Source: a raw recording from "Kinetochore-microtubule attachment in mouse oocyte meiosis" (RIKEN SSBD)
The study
The authors ask how the stability of attachments between kinetochores and spindle microtubules is regulated in space and time during meiosis I in mouse oocytes, looking at Aurora B/C kinase and the phosphatase PP2A-B56.

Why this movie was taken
It is one of a set of live recordings of oocytes expressing mNeonGreen-Nsl1, PP2A-B56ε-mNeonGreen or PP2A-B56ε-mNeonGreen-Nsl1. Nsl1 is a kinetochore protein, so joining B56ε to it is presumably meant to place the phosphatase subunit at kinetochores. Which fusion this oocyte had is not recorded. Left panel: confocal fluorescence, maximum projection of 17 planes 1.5 µm apart; green is the fusion, magenta is H2B-mCherry (chromosomes). Right panel: transmitted light, middle plane only. Each panel is 30 µm wide (0.068 µm per pixel). 150 frames, about 5 min apart, 0 to 744.5 min; the stage at time zero is not recorded. Depth is lost in the projection. Contrast is fixed per channel for this movie, so a weak channel may show mostly background; bleaching is uncorrected. Two frames are missing (black), and whole-field jumps are probably re-centring. Nobody selected this recording for its content.

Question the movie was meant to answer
Where is the green fusion over time, and how do the chromosomes behave in an oocyte expressing it?

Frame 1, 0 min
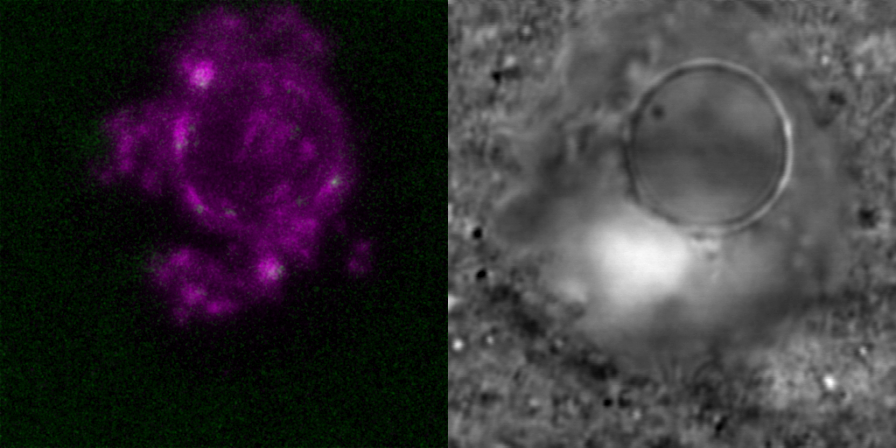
This is a mouse oocyte in prophase I, with its germinal vesicle (the nucleus) intact; whether it is still arrested or was released just beforehand cannot be told from one frame. Transmitted light shows a smooth nucleoplasm, free of the granules that fill the surrounding cytoplasm, and one large, round nucleolus about 11 µm across. H2B-mCherry shows the chromatin still decondensed, partly wrapped as a rim around the nucleolus and partly in diffuse patches elsewhere in the nucleus. The brighter clumps are probably chromocentres, where pericentromeric heterochromatin gathers. The fusion is weak, but small foci sit on the perinucleolar rim and on those clumps, as expected if it already marks centromeres. That would fit an Nsl1-containing construct, though it cannot identify which one.

When arrest is released, Cdk1 activation normally dissolves the nuclear envelope and the nucleolus, and chromatin condenses into 20 bivalents. A spindle then assembles without centrosomes, and kinetochores capture its microtubules over several hours. Aurora B/C phosphorylates kinetochore proteins and weakens attachments; PP2A-B56 opposes it, allowing them to stabilise (PMC7072534). Tethering B56ε to Nsl1 would probably shift that balance early, perhaps locking in wrong attachments. The experiment asks how chromosomes then align and separate. None of this has begun: there are no individual bivalents, so no attachments can yet be judged.

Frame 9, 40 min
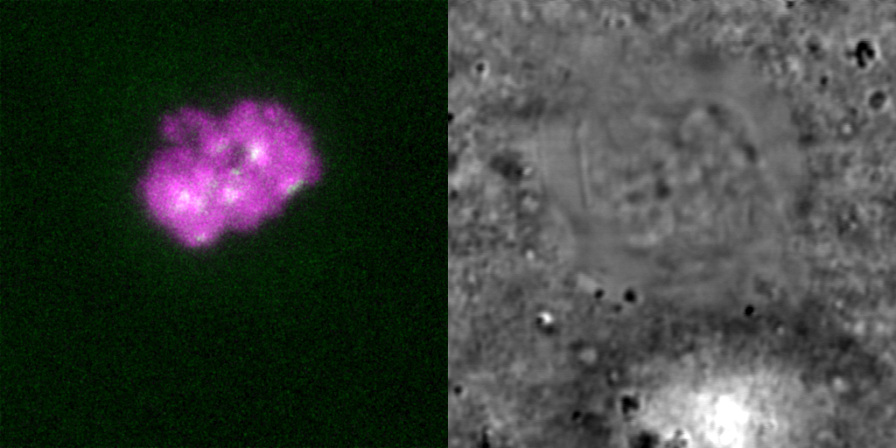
The oocyte has undergone germinal vesicle breakdown and entered meiosis I, so at time zero it was probably already released from arrest. Until 30 min the nucleolus stays sharp and full-sized, while fusion foci become more distinct on its rim and on chromatin clumps, so centromeric loading probably begins before the envelope opens.

The switch then takes at most 10 min. At 35 min the nucleolus is a shrunken remnant and diffuse fusion fills the formerly dark nuclear region. Cytoplasmic protein has probably entered through a leaky envelope, looking concentrated there because organelles are still excluded. By 40 min the haze has largely dispersed, the nucleolus is gone, and folds bordering the smaller clear zone may be envelope remnants.

H2B-mCherry chromatin has collapsed from about 20 to 12 µm and brightened, consistent with Cdk1-driven condensation. Some fusion foci remain on this mass, but bivalents are unresolved, so attachments still cannot be judged.

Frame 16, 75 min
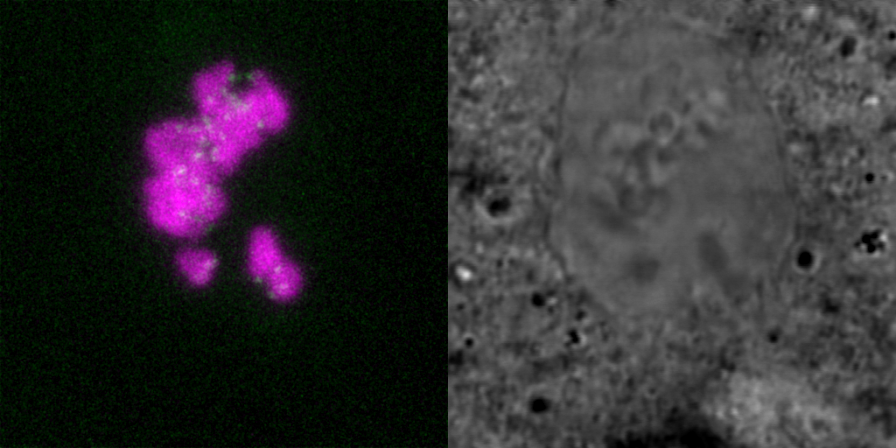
The oocyte is starting to individualise its chromosomes, probably as its spindle begins to assemble. H2B-mCherry chromatin stays one compact mass through 50 min, then becomes lobed by 60 min. Between 65 and 70 min a small body and an elongated one, probably one and one or two bivalents, detach and drift a few micrometres away. Most bivalents remain fused in the main mass.

The fusion sharpens from blurred patches into many small foci, consistent with kinetochores maturing and clustered centromeres separating. Foci lie on the outer edge of the outgoing chromatin before and as it protrudes, suggesting pulling at kinetochores. Microtubules pushing chromosome arms outward, as described in other mouse oocytes, could also contribute; microtubules are unlabelled here. Away from the chromatin, the fusion also forms a faint haze on one side and, from about 45–50 min, a faint compact patch on the other. These may be early microtubule-organising centres, though that is a guess.

The clear zone changes from an angular outline to a smooth oval about 16 by 19 µm, probably a membrane-bordered, organelle-poor space for the spindle. No aligned plate exists yet, so attachment stability remains untested.

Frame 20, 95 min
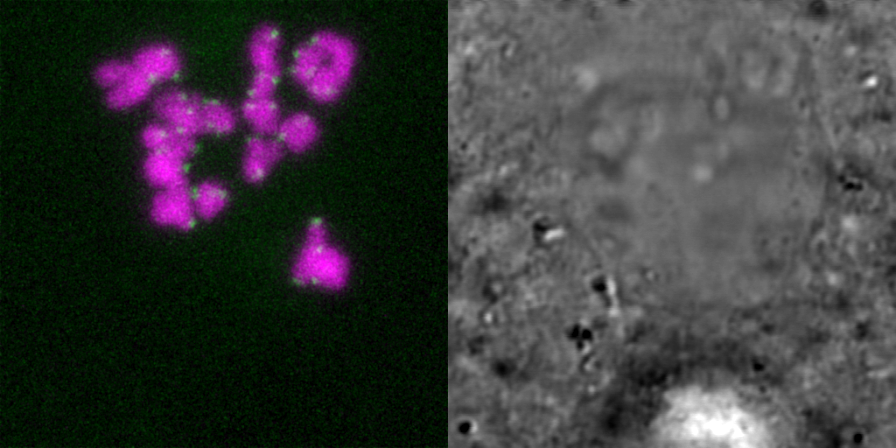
The oocyte is resolving its chromosomes into individual bivalents and dispersing them, as expected in early prometaphase I. The H2B-mCherry mass becomes strongly lobed by 80–85 min, then opens by 90–95 min into a loose, hollow array of short rods, clumps and one ring about 4 µm across, possibly a ring bivalent.

Fusion foci now stand out at chromosome edges, often near one another, as expected for kinetochores. Many face the hollow, which weakens my earlier idea that outward pulling at kinetochores leads this dispersal. A central microtubule ball could instead push arms outward while kinetochores stay near its surface; other mouse oocytes form a similar "prometaphase belt".

The smaller outlying body rejoins its neighbours by 80 min. The other remains apart and grows a tapered neck, with foci at its tip and opposite base. Opposed kinetochore pulling could stretch it, but overlapping bivalents could look the same. No plate has formed, so stable biorientation is not shown.

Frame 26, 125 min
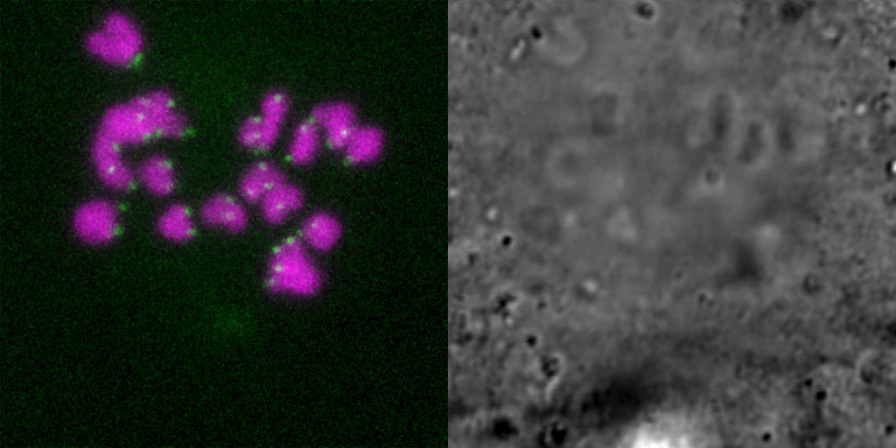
The oocyte is spreading its bivalents around a growing hollow, still in early prometaphase I. H2B-mCherry bodies separate from 100 min, and one, isolated by about 110 min, stays several micrometres from the main group. The ring at 95 min opens from 100 min and is several adjoining bodies by 120–125 min, so it was probably neighbouring bivalents, not a ring bivalent.

Fusion foci on many outer bivalents face the interior, often paired on the same side and sometimes standing just off the chromatin. This strengthens the idea of a central microtubule mass engaging kinetochores while arms are pushed outward. Such orientation suggests lateral or unsettled attachment, not stretched biorientation. The tapered body keeps its neck until 120 min, then becomes blunter with foci along its inner edge; the pull on it, if any, was not held.

Faint fusion haze lies above the array, and from 105–110 min a compact patch is distinct below it, on the side where a similar patch lay at 50–65 min. These may be forming spindle poles, but without a microtubule marker that is a guess.

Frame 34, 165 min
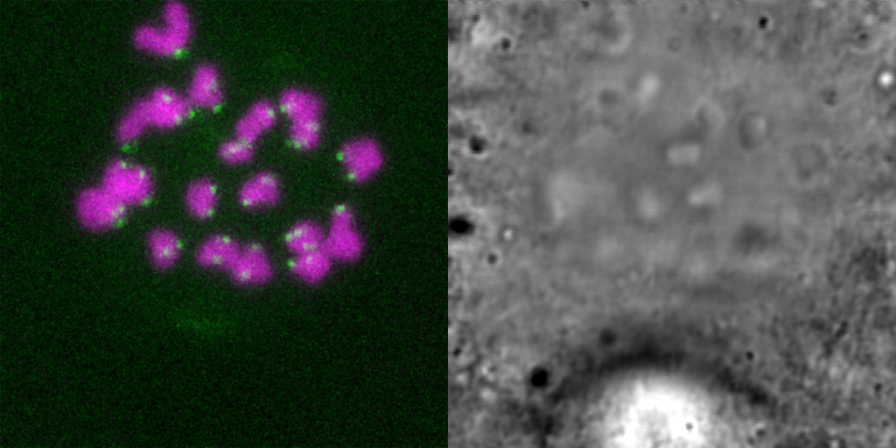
The oocyte is still in early prometaphase I, about two hours after germinal vesicle breakdown, and is spacing its bivalents out over a shell rather than aligning them. The H2B-mCherry array stays about 20 µm wide, so bivalents are mainly separating from neighbours: the long crescent sheds one body by 145 min and divides in two by 160 min, and another body slips inward by 165 min. Chromosomes in the interior, with foci visible on their faces, probably lie above or below a central microtubule mass.

The isolated outer body becomes V-shaped by 140 min, its fusion foci together at the inward-facing apex and its arms trailing outward. This fits kinetochores held at the spindle surface while arms are pushed away. A few interior bodies carry foci at opposite ends, perhaps an early step toward biorientation, but they are not obviously stretched. If B56ε is tethered here, it has not produced rapid, general biorientation. The faint patch below the array persists, still possibly a pole.

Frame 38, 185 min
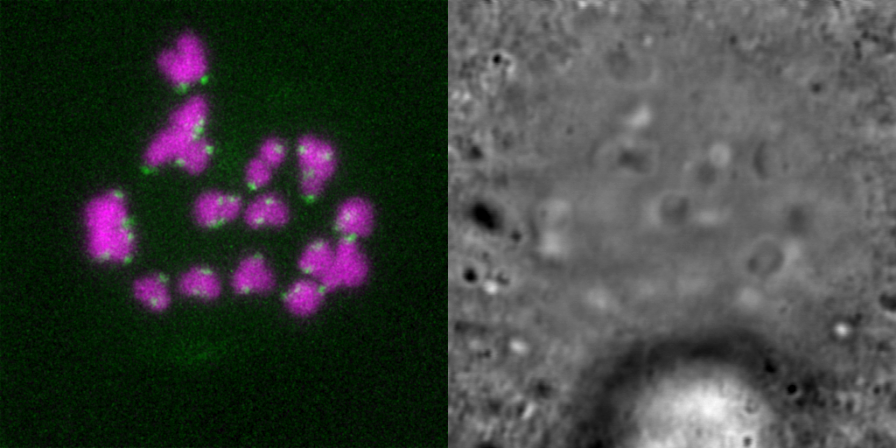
The oocyte is still in early prometaphase I, with bivalents being repositioned one by one and no plate forming. The clearest move is a small H2B-mCherry body beside an interior rod. It separates by 175 min, crosses a few micrometres and overlaps another interior body by 185 min. The remaining rod becomes two-lobed, with fusion foci at its ends, as if its homologous kinetochores were starting to be pulled apart. One frame, however, cannot distinguish stretch from rotation.

Along the lower side, a body leaves a cluster by 175 min, and several bivalents now sit in an evenly spaced row. Some carry foci on opposite faces, roughly in line with the faint patch below, as early biorientation toward a pole there would predict. Others do not follow: the left-hand cluster keeps foci along its inward edge, and the upper group gathers into a triangle with one focus just beyond its tapered tip. The outer bivalent becomes more compact but is not drawn in, so attachment progress looks uneven.

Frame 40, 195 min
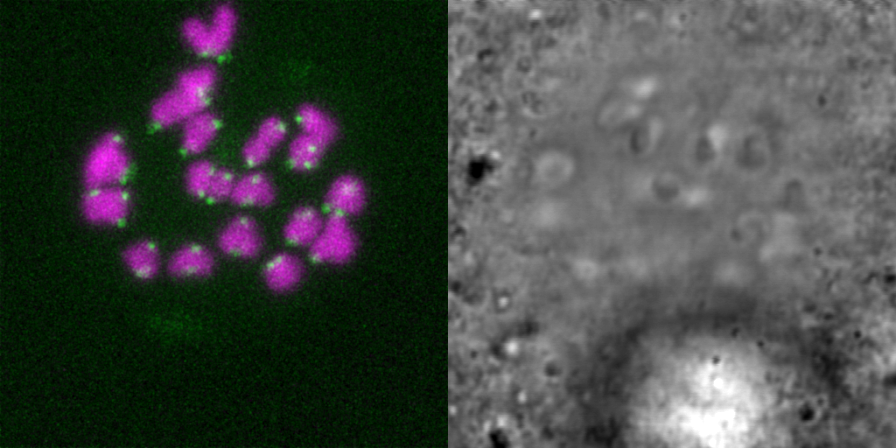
The oocyte is carrying more bivalents toward biorientation as its spindle probably becomes bipolar, though it is still in prometaphase without a plate. The rod keeps fusion foci at its opposite ends through all three frames, which favours real opposed attachment over the rotation I left open at 185 min. A second body draws away from the upper triangle and by 195 min is elongated along nearly the same slant, also with end foci.

Both lie roughly along the line between the lower fusion patch and a faint patch above the array, supporting these as poles, although microtubules are unlabelled. Three lower-row bivalents keep foci on opposite faces, as biorientation would predict.

Other bivalents lag. The left-hand cluster divides into two, with several foci still facing inward, and a body freed from the lower group has its foci together on one side. The outer bivalent opens into a V again, foci at its inward apex, and slides sideways about 2 µm relative to the lower row without joining the others.

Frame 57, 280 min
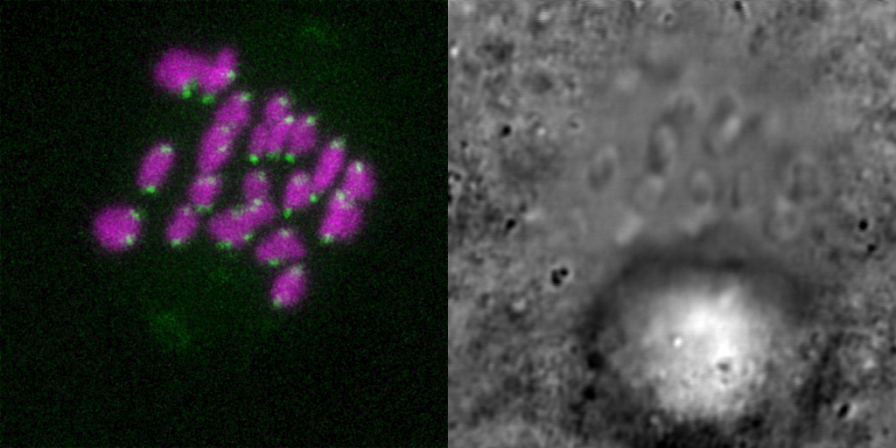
The oocyte has moved most of its bivalents toward biorientation on a probably bipolar spindle, about four hours after germinal vesicle breakdown. Bivalents begin filling the hollow at 205–210 min and occupy it by about 225 min. By 250–265 min many H2B-mCherry bodies lie parallel, with fusion foci at opposite ends, as expected if homologous kinetochores are pulled toward opposite poles. Their shared slant matches the line between the two faint fusion patches, now roughly 22 µm apart versus 19 µm at 195 min, so the spindle may be lengthening. A bivalent that left the lower group by 210 min, rounded with its foci on one side, elongates with end foci by 250–280 min, as if it exchanged an unsettled attachment for an opposed one.

The left-hand cluster resolves into at least three bivalents: one becomes an isolated rod by 240 min and keeps its end foci through 280 min. Its rounder neighbour drifts outward and meets the outer bivalent by 265–280 min. These two and the lower-left body keep their foci facing inward without stretching, so they probably remain unaligned at the spindle surface. The others still cover 12–14 µm along the axis, so this is late prometaphase at most. Kinetochore localisation persists; the construct remains unidentified.

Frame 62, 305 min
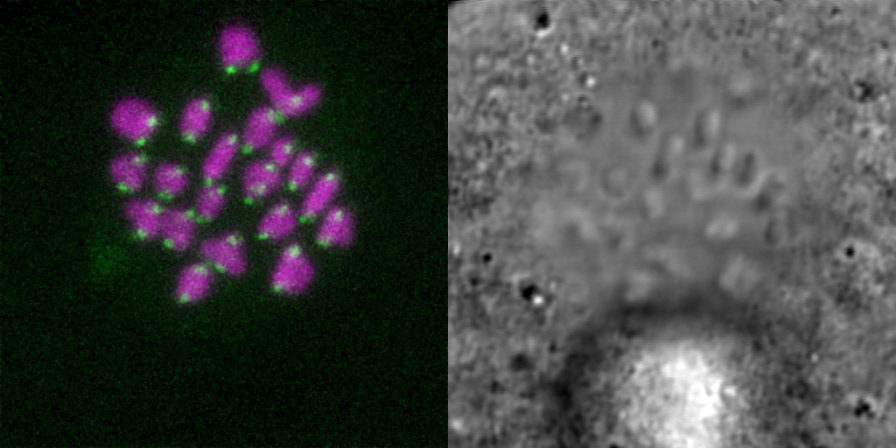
The oocyte is turning its spindle while still in prometaphase, and the bivalents are separating into a countable set without forming a plate. Two outlying bivalents and the lower fusion patch swing the same way around the array, the patch by about 30° and the bivalents by about 35–55°, which re-centring cannot produce. End-to-end fusion foci turn much less, while many bivalents look shorter and rounder and the upper patch fades. The spindle is therefore probably turning in three dimensions, with a tilt out of the plane, not simply rotating within it; weaker kinetochore pulling could also shorten bivalents.

By 305 min I count about 20 H2B-mCherry bodies, the number expected for mouse meiosis I. Most keep fusion foci at opposite ends, so opposed attachments appear to hold through the turn.

Three peripheral bivalents do not join them. The touching pair parts by 290 min: one becomes a V with foci at its inward apex, and the other keeps two inward-facing foci, as does the rounded left-hand bivalent. These probably still lack biorientation.

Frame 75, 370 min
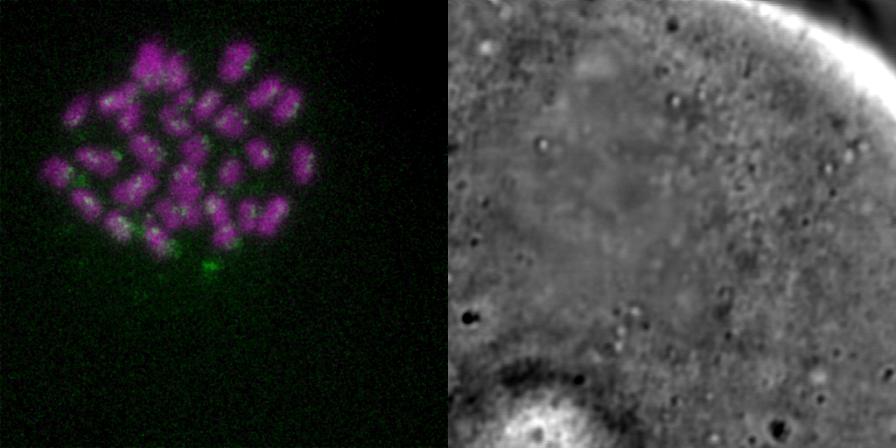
The oocyte has probably entered anaphase I, with homologous chromosomes separating between 360 and 365 min, about 5.5 h after germinal vesicle breakdown. About 20 bodies become about 27 by 365 min and roughly 30 smaller ones by 370 min, many overlapping, as expected if two separating sets are projected together; tilt alone would not raise the count. Fusion foci dim abruptly at the same step, so kinetochores may be losing fusion or being reorganised as Cdk1 falls.

Before this, the spindle probably turned nearly parallel to the optical axis. From 320 to 360 min, evenly spaced bivalents look rounder and their end foci shift onto the H2B-mCherry faces, as foreshortened, biorientated pairs would in a plate seen end-on. How tightly that plate formed is therefore hidden.

Two rounded bivalents and the V keep inward-facing foci at the rim through 360 min, so anaphase apparently began with them still not biorientated. In mouse oocytes the spindle checkpoint responds only weakly to a few misaligned chromosomes (PMC3898714); kinetochore-tethered B56ε, if present, might weaken it further. Segregation errors are possible but cannot be judged here. The compact fusion patch beside the array may be a pole or the first midzone signal.

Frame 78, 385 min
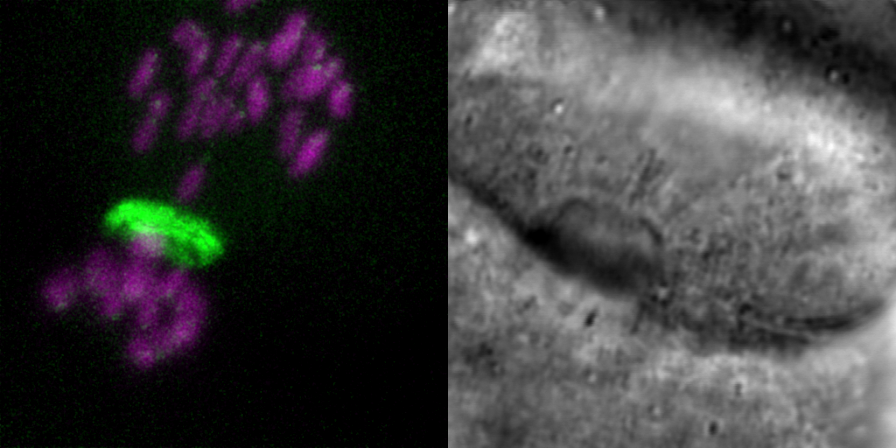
The oocyte is completing anaphase I and dividing its cytoplasm, confirming that homologues were separating at 370 min. At 375 min the two H2B-mCherry sets still overlap in projection; by 380 min they draw apart as the spindle turns more side-on, and by 385 min they lie on opposite sides of a deep furrow. The outer compartment is probably the forming polar body.

The fusion shifts strongly to the spindle midzone: threads and spots among and beside the chromosomes at 375 min become a fibrous band by 380 min, which narrows from about 13 to 8.5 µm by 385 min, probably squeezed by the furrow. PP2A-B56 acts with KIF4A at the anaphase midzone in other cells (PMC7108865), whereas Nsl1 alone would not be expected there, so a B56ε-containing construct now seems likelier.

One chromosome trails behind the outer set beside the band, so lagging is possible. The inner set is more clustered, but equal segregation cannot be judged, because the outer set reaches the field edge.

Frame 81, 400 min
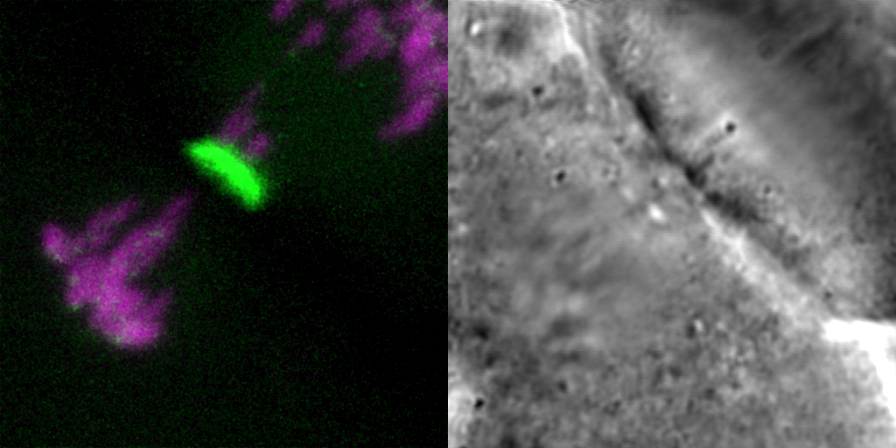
The oocyte is pulling its homologue sets apart while cytokinesis tightens around the central spindle. H2B-mCherry in the inner set changes from a rounded cluster touching the midzone into a mass with long arms tapering back toward it, as expected when kinetochores lead and arms trail. Some fusion foci lie on its poleward edge.

The midzone fusion band condenses from a fibrous disc about 9 µm wide to a thin plate of about 7 µm, mostly by 395 min. It sits where the two compartments meet, so constriction probably compacts the antiparallel microtubules there, then slows. The outer compartment is about 30 µm or more long, large for a polar body.

Three outer-set chromosomes stay within a few micrometres of the band as their neighbours move off, so lagging is now more convincing than the single one I noted. The longest inner arm points toward them. A stretched bridge is possible, but the bright fusion could hide thin chromatin crossing the band.

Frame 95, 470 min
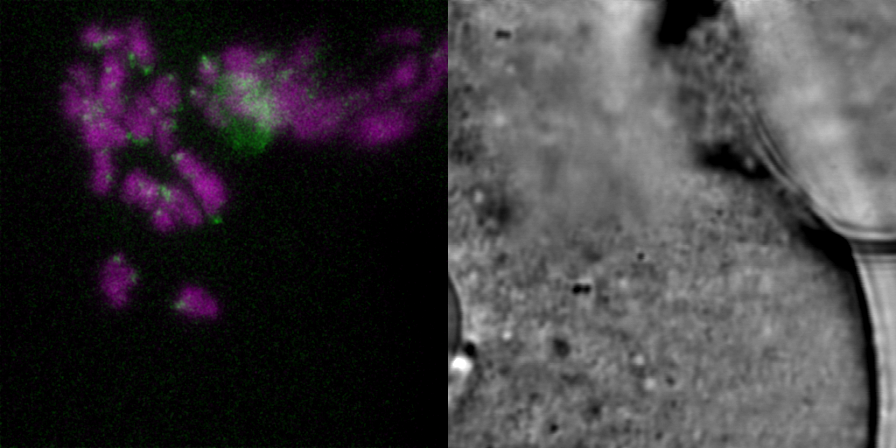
The oocyte is leaving anaphase I and probably entering prometaphase II directly, as mouse oocytes do, since no nucleus reforms. The inner H2B-mCherry set stays compact through 425 min, becomes lobed with distinct fusion foci by 445 min, then spreads into separate chromosomes. Two lie several micrometres from the rest by 470 min. Such loosening would fit Cdk1 rising again and a new spindle assembling, but microtubules are unlabelled.

The furrow stalls: the midzone fusion plate narrows from about 6.5 to 5.5 µm by 425 min, then keeps that width and stays bright to about 460 min. The passage between the compartments therefore probably remains several micrometres wide. At 465–470 min the plate turns more face-on and dims while kinetochore foci sharpen, so fusion may be starting to leave the midzone, although tilt alone would lower its apparent brightness.

The longest inner arm, a possible bridge in my last note, becomes a separate body by 425 min and stays near the midzone with foci at 445–460 min, so it is more likely a lagging chromosome. By 470 min outer-set chromosomes overlap the plate and the cell boundary there looks interrupted. Tilt could cause both, but furrow regression is possible.

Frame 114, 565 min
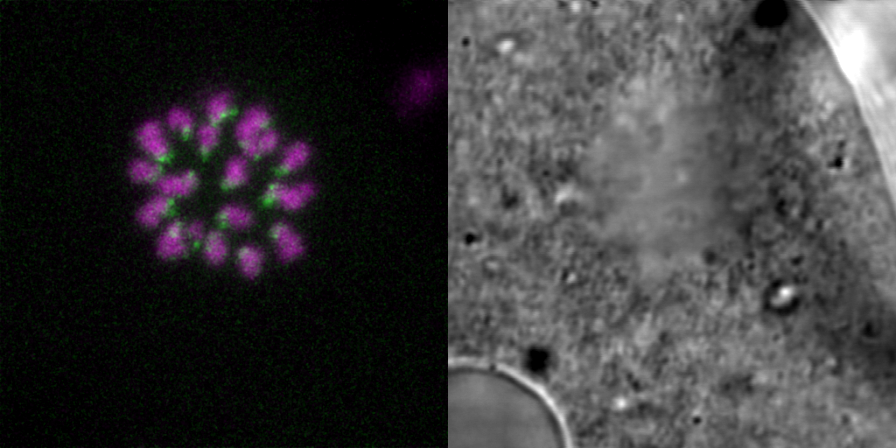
The oocyte has assembled its retained chromosomes around what is probably a new meiosis II spindle. The inner H2B-mCherry set loosens into separate bodies scattered over at least 20 µm at 500–520 min, then gathers, mostly by 535 min, into a rosette about 12–14 µm wide. Fusion foci on most chromosomes face inward while arms point out, as expected for kinetochores held on a central spindle. An organelle-poor zone there fits, but a prometaphase ring and an MII plate seen end-on look alike, so biorientation is unproven.

The midzone fusion dims but keeps its form: a chromatin-free ring about 5–6 µm across at 485 min and a compact edge-on plate at 500 min, still glimpsed at the field edge near 545 min. It is probably a midbody, but a wide one. A rounded compartment lies beyond it at 485 min, and a curved border remains visible beside the rosette, though blurred by 565 min. The furrow therefore has not visibly opened, and any lagging chromosomes had cleared it.

I count roughly 18–20 bodies. One small body recurring from 500 min could be a single chromatid, but overlap prevents judging ploidy.

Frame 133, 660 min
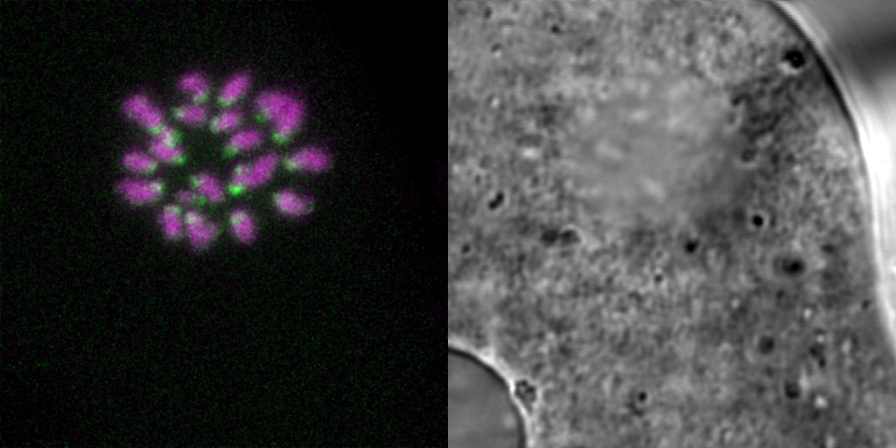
The oocyte is holding its retained chromosomes on a probable meiosis II spindle, with no sign of anaphase over these 95 minutes. That fits the metaphase II arrest mouse eggs normally keep until fertilisation, although a prolonged prometaphase would look similar. The H2B-mCherry rosette never splits into two sets, fusion foci stay mainly at the inward ends of the chromosomes, and the organelle-poor zone persists around them.

The array is held but not frozen. It stays about 12–15 µm wide throughout, apart from a brief widening to about 16 µm when one left-hand chromosome sits further out at 630–640 min; the rim is even again by 655–660 min. Individual chromosomes shift by a micrometre or two, and a central hollow becomes clearer as neighbours rearrange.

The border with the outer compartment changes more. A dark line beside the rosette, seen in transmitted light to about 605–610 min, is gone by 620 min, and granular cytoplasm then runs unbroken from the spindle to the cell edge in this plane. The furrow may be opening, or the outer compartment may have moved out of the plane.

About 20 bodies remain; small ones recur, but single chromatids cannot be established through overlap.

